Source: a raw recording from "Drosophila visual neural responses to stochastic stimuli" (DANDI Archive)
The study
The authors alter ion channel expression in single neuron types of the Drosophila motion-detection circuit and ask how the timing of excitatory and inhibitory inputs relates to the speed tuning of motion detection. Tm3 is an excitatory medulla input to the direction-selective T4 cells, which respond to moving light edges.

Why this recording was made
It is one of many in a collection measuring the responses of identified cell types, in control and manipulated flies, to visual stimuli. Here a living female fly carries RNAi against the potassium channel slowpoke in Tm3 (Tm3_ArcLD_SloRNAi). Tm3 neurons in the optic lobe are imaged by two-photon microscopy (930 nm) with the voltage indicator ArcLight, which dims slightly on depolarisation. One greyscale panel shows fluorescence; no structures are labelled. The clip is an excerpt (raw frames 946-1725 of 10060), 0 to 59.69 s, 195 frames of 4 averaged raw frames, about 0.31 s apart, assuming the stated 13 Hz (the series header says 3 Hz, taken as an error). Smoothed 1 px, fixed contrast, gamma 0.8, enlarged 2x; orientation and scale unknown. Stored frames appear already motion-corrected, which can leave black margins and jumps; bleaching is uncorrected. The stimulus during this clip is not stored; stripes or uniform flicker are probably stray stimulus light. Voltage signals may be too small to see.

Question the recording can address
Does fluorescence in the labelled Tm3 neurons change during the clip, where and when, and can any change be told apart from movement, bleaching or stray light?

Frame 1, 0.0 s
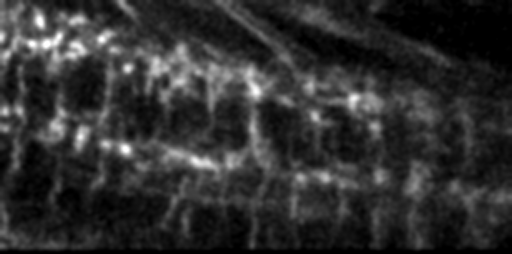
Tm3 neurons form a repeating array across the fly's medulla, and in this frame their arbors are held at some unknown membrane voltage, since one image offers no baseline. Thin processes run roughly parallel between two bright, knotty bands, as expected for Tm3 neurites crossing the neuropil and spreading wide collaterals in M1 and M5 [PMC5435463]. The outer band, beside oblique fibres that probably lead to cell bodies outside the neuropil, is likely the distal arbors near M1; the inner band is probably around M5, with fainter neurites continuing toward the deeper layers where Tm3 contacts T4. This layer assignment is inferred from known anatomy, and in connectome work Tm3 processes sit between columns rather than belonging neatly to one [PMC5435463].

In other work, light increments depolarise Tm3 by relieving inhibition, through glutamate from L1 but also through GABA [PMC6845231], and Tm3 excites T4, probably cholinergically. Slowpoke, a calcium-activated potassium channel, normally helps repolarise membranes; knocking it down may alter how quickly Tm3 responds and recovers, and so T4's speed tuning. ArcLight should report depolarisation as a small dimming in the membrane of the arbors.

The bright spots in the outer layer and at the inner band probably reflect densely packed, indicator-rich membrane lying in the focal plane, rather than more active cells. A real response would dim columns or layers without displacing them, then recover.

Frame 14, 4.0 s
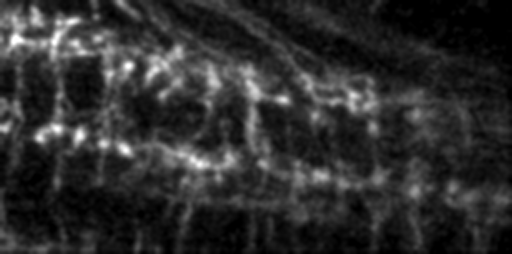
The brain moved relative to the focal plane, probably along the imaging depth, so at 4.0 s the scan cuts through different parts of the Tm3 arbors. Much the same plane was visited at 0.9 s; the brain swung away by 1.5 s, stayed near its starting plane from 1.8 to 3.7 s, then jumped again. In one column, a neurite that was broken midway now runs unbroken from the outer band to the inner one, while its neighbour loses its clean outline. Inner-band knots change shape, and different fibres appear outside the neuropil and toward the deeper layers. Arbors cannot regrow in under a second and then revert, so the redrawing is displacement. The fly's own movement is a likely cause: in other tethered flies, leg, proboscis or head-muscle contractions push the brain.

A second change rides on the movement. The field as a whole is about 6% dimmer at 4.0 s than at 0.9 s, although nearly the same neurites are in focus and equally sharp. Depolarisation of many Tm3 cells together would dim ArcLight like this, but so could a fall in laser power or a small remaining difference in depth, and one dip cannot separate them.

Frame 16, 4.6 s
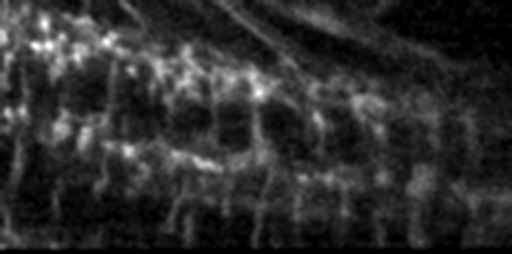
The brain swings back, returning the Tm3 arbors within about 0.6 s to almost the plane they occupied at 1.5 s. At 4.3 s both arbor bands soften and their brightest knots fade because the tissue moved during the averaged raw frames; by 4.6 s different branches are sharp. Toward the brighter end of the bands, one neurite loses its shaft between the two layers, while the shaft in the next column goes from diffuse to a clean single line. Inner-band knots there spread into broader patches, and several neurites passing deeper come into view. The central column keeps its shaft throughout, so the displacement is probably only a few micrometres, and muscle contraction remains the likely driver.

Blur does not explain everything. It redistributes light within the field, yet the field at 4.6 s is still nearly 6% dimmer than at 1.5 s with much the same branches in view. A dimming shared by arbors and shafts therefore persists through the movement. Widespread Tm3 depolarisation is one possible cause, weaker excitation light another.

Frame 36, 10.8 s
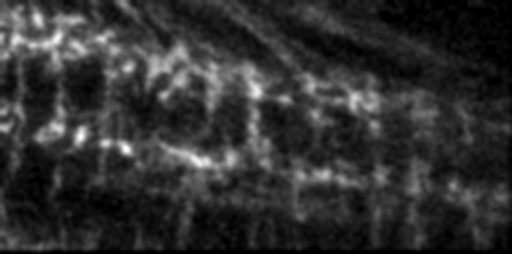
The Tm3 arbors brighten back over several seconds while the brain stays mostly, but not fully, near one plane. From 4.6 to about 8 s the same shafts and inner-band knots persist with slight jitter, and the field as a whole gains about 6%, undoing the fall seen near 4 s. A slow repolarisation across many Tm3 cells would brighten ArcLight this way; drifting excitation light would too. At 8.3 s a sharp movement blurs every arbor for one averaged frame, and the plane settles slightly displaced by 8.6 s without an equal loss of light, which shows that blur alone does not produce the earlier dimming.

Between 9.8 and 10.8 s the brain moves again. The neurite that lost its shaft at 4.6 s again spans the two bands, the next column's shaft turns diffuse, the nearby inner-band patches tighten into knots, and several deeper neurites fade. This largely restores the 4.0 s plane, as when a muscle contracts and relaxes, yet the field is now about 6% brighter than it was there. The knots' brightening is therefore partly refocusing, with a smaller shared recovery that focus does not account for.

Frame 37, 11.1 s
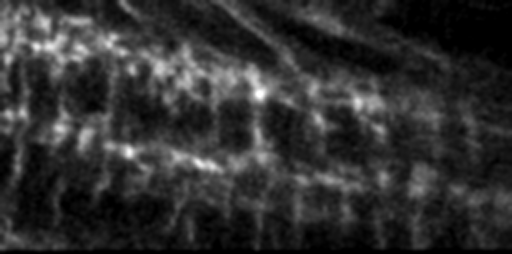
The brain moves again within about 0.3 s, so a different slice of the Tm3 arbors comes into focus. Toward the brighter end of the bands, one column's shaft fades between the layers while the next sharpens into a clean line, inner-band knots spread into patches, and thin neurites passing deeper reappear. This resembles the arrangement of 4.6 to 9.8 s, so the return to the earlier depth reported at 10.8 s was brief, perhaps part of a quick muscle twitch.

In the central column, the outer knot brightens while the shaft just below it thins and dims; its neighbour's thick descending process becomes a faint strand. Read as voltage, this would require opposite changes a few micrometres apart in what is probably one neuron. That is unlikely in such a compact neurite, and would not explain the altered branch outlines. Any Tm3 response here is inseparable from movement.

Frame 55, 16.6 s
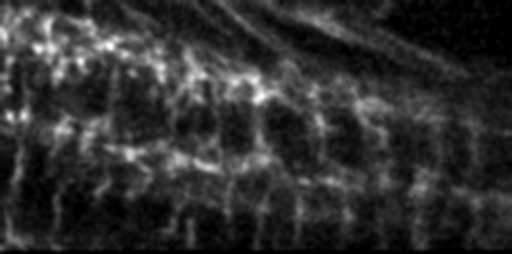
The Tm3 arbors dim together and start to recover while they hold nearly still, then the brain moves again between 15.7 and 16.6 s. From 12.0 to 15.7 s the outer knots, the paired inner-band knots and the shafts joining them keep their shapes, apart from slight softening near 14.5 s. Yet the field falls by about 3 to 4% between 13 and 14.5 s, briefly more at 14.2 s, and regains much of this by 16 s. The dip follows the one near 4 s by ten seconds. Weak, widespread Tm3 depolarisation, perhaps driven by a repeating stimulus, would fit; a cyclic change in excitation light remains possible. A single recovery this shallow says little about slowpoke.

The later movement is a swing in both directions: at 16.0 s the brain returns close to its 10.8 s plane, blurs at 16.3 s and by 16.6 s has gone past its earlier position the other way. At the brighter end of the bands, two shafts fade between the layers and several outer knots dim, while new beaded branches appear just beneath the outer band and additional fibres come into view outside the neuropil. Voltage cannot swap branches, so a shift in depth, probably driven by muscle, explains this part.

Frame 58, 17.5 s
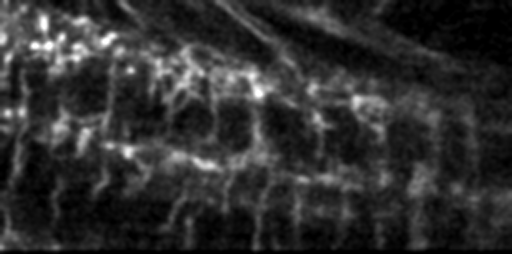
The brain settles back over about 0.9 s, bringing Tm3 neurites displaced at 16.6 s back into the focal plane. At the brighter end of the bands, two shafts that had been faint between the layers sharpen from 16.9 s and are nearly continuous by 17.5 s. The deeper oblique neurite regains its upper stretch. This more gradual recovery would fit a muscle relaxing after a contraction, though no muscle is visible.

Several outer knots also brighten, as ArcLight would on repolarisation. But they tighten as they brighten, and the field as a whole stays level, so refocusing explains the change better than voltage. At 17.5 s a thin side branch links one shaft to an inner-band knot. The same branch was in view at 1.5 and 3.4 s, so this is probably a Tm3 collateral near M5 returning to focus rather than growing. No slowpoke-dependent recovery can be inferred here.

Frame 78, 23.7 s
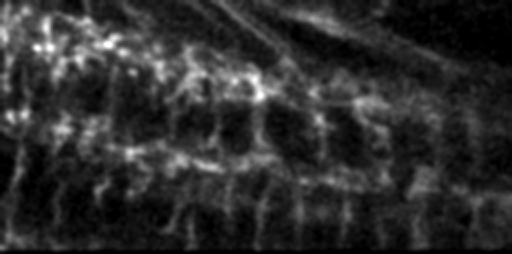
The brain drifts slowly this time, carrying some Tm3 neurites out of the focal plane over several seconds, with small wobbles, rather than in one twitch-like jump. Toward the brighter end of the bands, one shaft softens by 19.7 s, partly sharpens at 20.6 s, then fades to a faint strand by 23.7 s. Beside it, the compact inner-band knot spreads into a mottled patch and the thin collateral seen at 17.5 s loses its outline, which supports the earlier reading that focus, not growth, made it appear. The outer knot above that shaft stays bright while the inner arbor changes shape, and a neighbouring shaft's hooked lower end sharpens by 23.7 s, so neither voltage nor bleaching explains these local changes. Gradual change in muscle tone or slow settling of the brain is a likely cause.

From about 22 s the field as a whole also slips by roughly 3%, without a jump in focus. It comes about ten seconds after the previous shared dimming began. Such a slide could be weak Tm3 depolarisation, but nothing here fixes its source or shows what the loss of slowpoke does.

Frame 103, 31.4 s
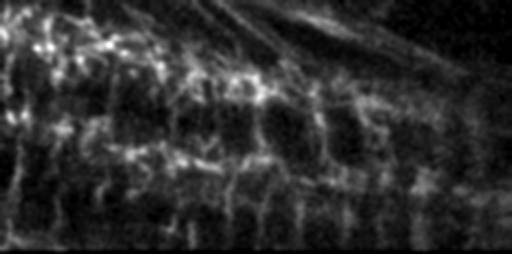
The Tm3 arbors dim together a third time and then brighten strongly, while the brain shifts back and forth. The field falls to its lowest level at 24.3 to 24.6 s and recovers most of the loss by 25.5 s; by 29 to 31 s it is nearly 10% brighter than at the trough. The dip comes ten seconds after that near 14 s, which random twitches would not readily produce. It accompanies a quick movement: at 24.0 s the arbors return for one frame to the 17.5 s plane, then blur at 24.3 s. So some local fading is focus, but blur at 8.3 s caused no comparable loss, and a rhythmic shared dimming fits better. Periodic depolarisation of many Tm3 cells is a candidate, cyclic excitation light an alternative.

Local changes remain displacement. At 24.9 s the hooked branches beneath the inner band nearly vanish while one shaft between the bands becomes clearer, and the branches return by 26.2 s. At 29.5 s the plane jumps for a single frame and reverts. By 31.4 s the shaft with the hooked end has faded and a neighbouring column's beaded shaft runs continuously. The main knots are about as bright at 31.4 s as at 23.7 s, so bleaching is not evident here.

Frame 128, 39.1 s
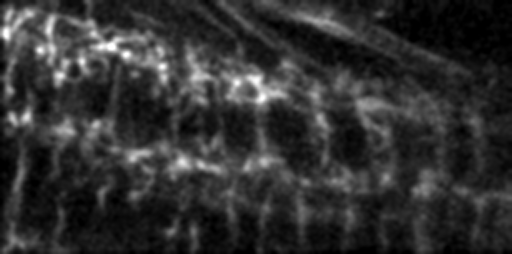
The Tm3 arbors dim and recover once more, and here the focal plane is steady enough to see it. Between 32.6 and 34.2 s the field loses about 5% while the knots, shafts and branches keep their arrangement; by 36 s it has regained some 4%. The trough follows the last one by ten seconds. Because the same neurites are in focus throughout, movement is a poor explanation. Weak depolarisation of many Tm3 cells, followed by repolarisation over one to two seconds, would fit ArcLight's direction and size, though a matching cycle in laser power cannot be excluded. What slowpoke loss does to that recovery cannot be judged.

Small displacements punctuate the interval, with brief jumps at 35.4 and 37.8 s. By 39.1 s a shaft toward the brighter end of the bands, faint until 37.8 s, becomes a clean straight line, and the branches just beneath the outer band resolve into a ring around a dark gap. Farther along the medulla, a shaft near the dim end stands out, while two neurites just below the inner band lose their upper stretches. Refocusing, probably muscle-driven, explains those local exchanges. The main knots remain bright, so bleaching is still not evident.

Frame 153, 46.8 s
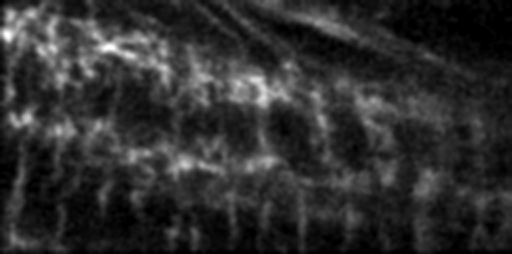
The brain jumps at 41.8 s, and the Tm3 arbors end up in a plane they do not leave for the rest of this interval. Every arbor blurs in that frame; by 44.3 s the branches have partly resharpened in a changed arrangement. Two compact outer knots dim and lose their round outlines across the jump, and a faint shaft beneath them can be traced to the inner band by 44.3 s. Before it, the clean shaft toward the brighter end of the bands had already faded by 40.3 s. A sudden muscle-driven shift that does not reverse, or a slip in how the brain rests, would fit.

The field also loses about 4% between 41.5 and 43 s and stays low until 46.8 s, centred about ten seconds after the previous shared dimming but longer than before. Depolarisation of many Tm3 cells would dim ArcLight in this way. Here the onset coincides with the jump and the arbors stay softer, so this cycle is weaker evidence than the dip near 34 s. Branches beneath the outer band soften and recover from frame to frame while the outermost knot stays bright, which is small movement rather than repeated depolarisation.

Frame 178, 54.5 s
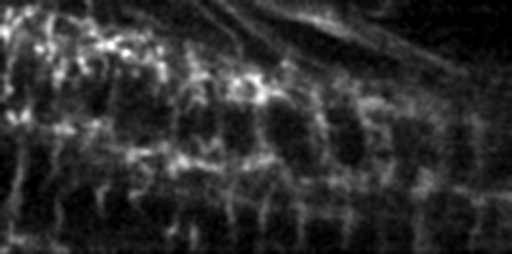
The Tm3 arbors brighten and come back into focus by 48.0 s, while the brain continues its small back-and-forth movements. The field regains about 4% over its level at 43 to 46.6 s, ending the long dimming; because sharpness returns with it, repolarisation and refocusing cannot be fully separated. Branches beneath the outer band, toward its brighter end, separate into distinct stubs, and the ring-like arbor in the central column regains its dark gap by 49.2 s. Both soften at 52.0 s and are sharp again by 54.5 s. Meanwhile one shaft becomes nearly continuous between the bands at 49.2 s, gives way to a thin oblique strand at 50.5 s, almost disappears at 52.0 s and partly returns.

Depolarisation and recovery would not swap a straight shaft for an oblique strand, so these local changes are displacement, with quick jumps at 49.5, 51.7 and 54.5 s. The paired inner-band knot nearby keeps its shape throughout, so each is probably slight, and muscle remains the likely but unseen driver. The main knots are as bright at 54.5 s as at 39.1 s, which argues against marked bleaching.

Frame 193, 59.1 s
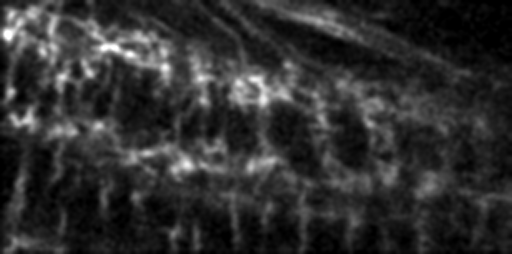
The Tm3 arbors stay close to one depth, while small brain movements keep carrying their thinnest neurites in and out of focus. Toward the brighter end of the bands, two neighbouring shafts are traceable at 56.0 s and through most of the next second, nearly disappear in a single displaced frame at 57.5 s, and are back at 57.8 s. Nearer the central column, another shaft is joined to the outer arbor by a slanting upper stretch. It is already in view at 54.8 s and stays traceable on and off, probably an existing neurite grazing the plane.

A twitch that reverses within 0.6 s explains the shafts' brief loss better than voltage: ArcLight dims only slightly on depolarisation, too little to nearly erase a neurite, and the outer and inner knots they join stay bright. Separately, the field dips shallowly near 55 s and is brighter again by 58 s, ten seconds after the dimming centred near 45 s but smaller than the earlier dips. A shared Tm3 response could produce this weak, recurring change; its source, and how slowpoke knockdown alters its timing, remain untested here.

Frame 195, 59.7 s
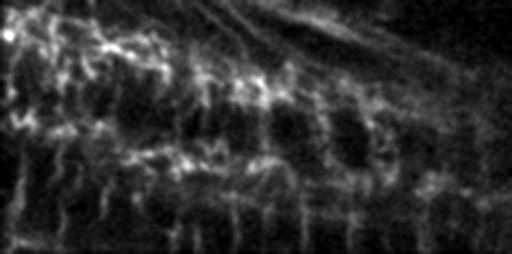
The brain makes one more small movement as the clip ends, shifting which Tm3 neurites lie in the focal plane within about 0.6 s. The slanting stretch that linked a shaft to the outer arbor beside the central column weakens at 59.4 s and is only a trace by 59.7 s, which supports the reading that it merely grazes the plane. The next shaft toward the brighter end is clear at 59.4 s, then fades. By 59.7 s the central arbor's ring has lost its clear dark gap, while several deeper neurites sharpen.

Depolarisation could dim the fading shafts, but not fill in the ring or sharpen deeper processes, and the main outer and inner knots stay bright. A slight, probably muscle-driven displacement fits better. This plane closely matches that of 44.3 s, yet the field is about 6% brighter now, so the shared dimming of that time was more than a change of focus. With no stored stimulus to align to, that dimming cannot be assigned to Tm3 voltage, and slowpoke's influence on response timing stays unknown.

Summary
Tm3 neurons carry the ON signal through the medulla. In other work, light increments relieve inhibition on them, glutamatergic from L1 and also GABAergic [PMC6845231], and they excite T4. Slowpoke normally helps repolarise membranes, so its knockdown could change Tm3 timing. Here Tm3 shafts join an outer arbor band, probably near M1, to an inner one, probably near M5, with neurites continuing deeper.

Two processes overlap. The brain moves: quick swings, many reversing within a second, came near 1, 4, 8.3, 10.8, 16, 24, 29.5, 35.4, 37.8, 41.8, 49.5, 51.7, 54.5 and 57.5 s, on top of a slow drift that replaced most branches in view by about 40 s and then nearly stopped. Muscle is a probable but unseen driver. Separately, the whole field dims by about 3–7% and recovers every ten seconds, with troughs near 4, 14, 24, 34 and 44 s and a weaker one near 55 s. The dimming is shared by the outer and inner arbors, the shafts and the fibres outside the neuropil.

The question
Yes, fluorescence changes, in two separable ways. Branches that exchange, blur or reappear report movement. The ten-second dimming does not: it persists when structural change is accounted for, it appears between frames showing nearly the same neurites (32.6 and 34.2 s; 4.0 and 10.8 s; 44.3 and 59.7 s), and branch structure has no ten-second rhythm. It scales with local brightness, so added stray light is unlikely, and no clear stray-light pattern was found. Whole-field brightness shows no marked bleaching; the inner band dims by roughly 10% across the clip, but focus drift cannot be separated there. The direction and size fit ArcLight reporting weak, widespread Tm3 depolarisation to a repeating stimulus. With no stimulus record this is a candidate response, not a demonstrated one. Laser power that varies with the trial, or a slight stimulus-locked movement, could mimic it.

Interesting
1. The rhythm grows along the medulla, from about 2% at the brighter end of the outer band to about 7% at the dim end. Two other slowpoke-knockdown flies show a ten-second rhythm of 6–8%, with troughs within about 1.5 s of the same point in a cycle counted from the recording start, which suggests a programmed trigger. One clear control recording lacks it, and another is too faint to judge, but their planes differ and their stimuli are unknown, so this is not evidence for a slowpoke effect. ArcLight responds within tens of milliseconds [PMC3842285], so changes lasting seconds would reflect the cells or the stimulus rather than the indicator. Confidence is high for the rhythm, low to moderate for voltage. Aligning to stimulus times, with a voltage-insensitive second fluorophore, would test it.

2. Quick, reversible displacements ride on a slow, one-way drift. Muscle twitches plus settling of the brain could explain this. The movement is well supported, its cause only a guess. Filming the legs and proboscis while imaging a volume would test it.

3. Faint strands below the inner band and near the deep edge may be Tm3's deeper arbors near M9–M10, where it contacts T4, and the nearly continuous outer and inner bands suggest that neighbouring cells overlap and pool input, as their wide M1 and M5 collaterals would allow [PMC5435463]. Confidence is moderate for the overlap, low for the deep layer and for function. A z-stack with a layer marker and single-cell labelling would test both.

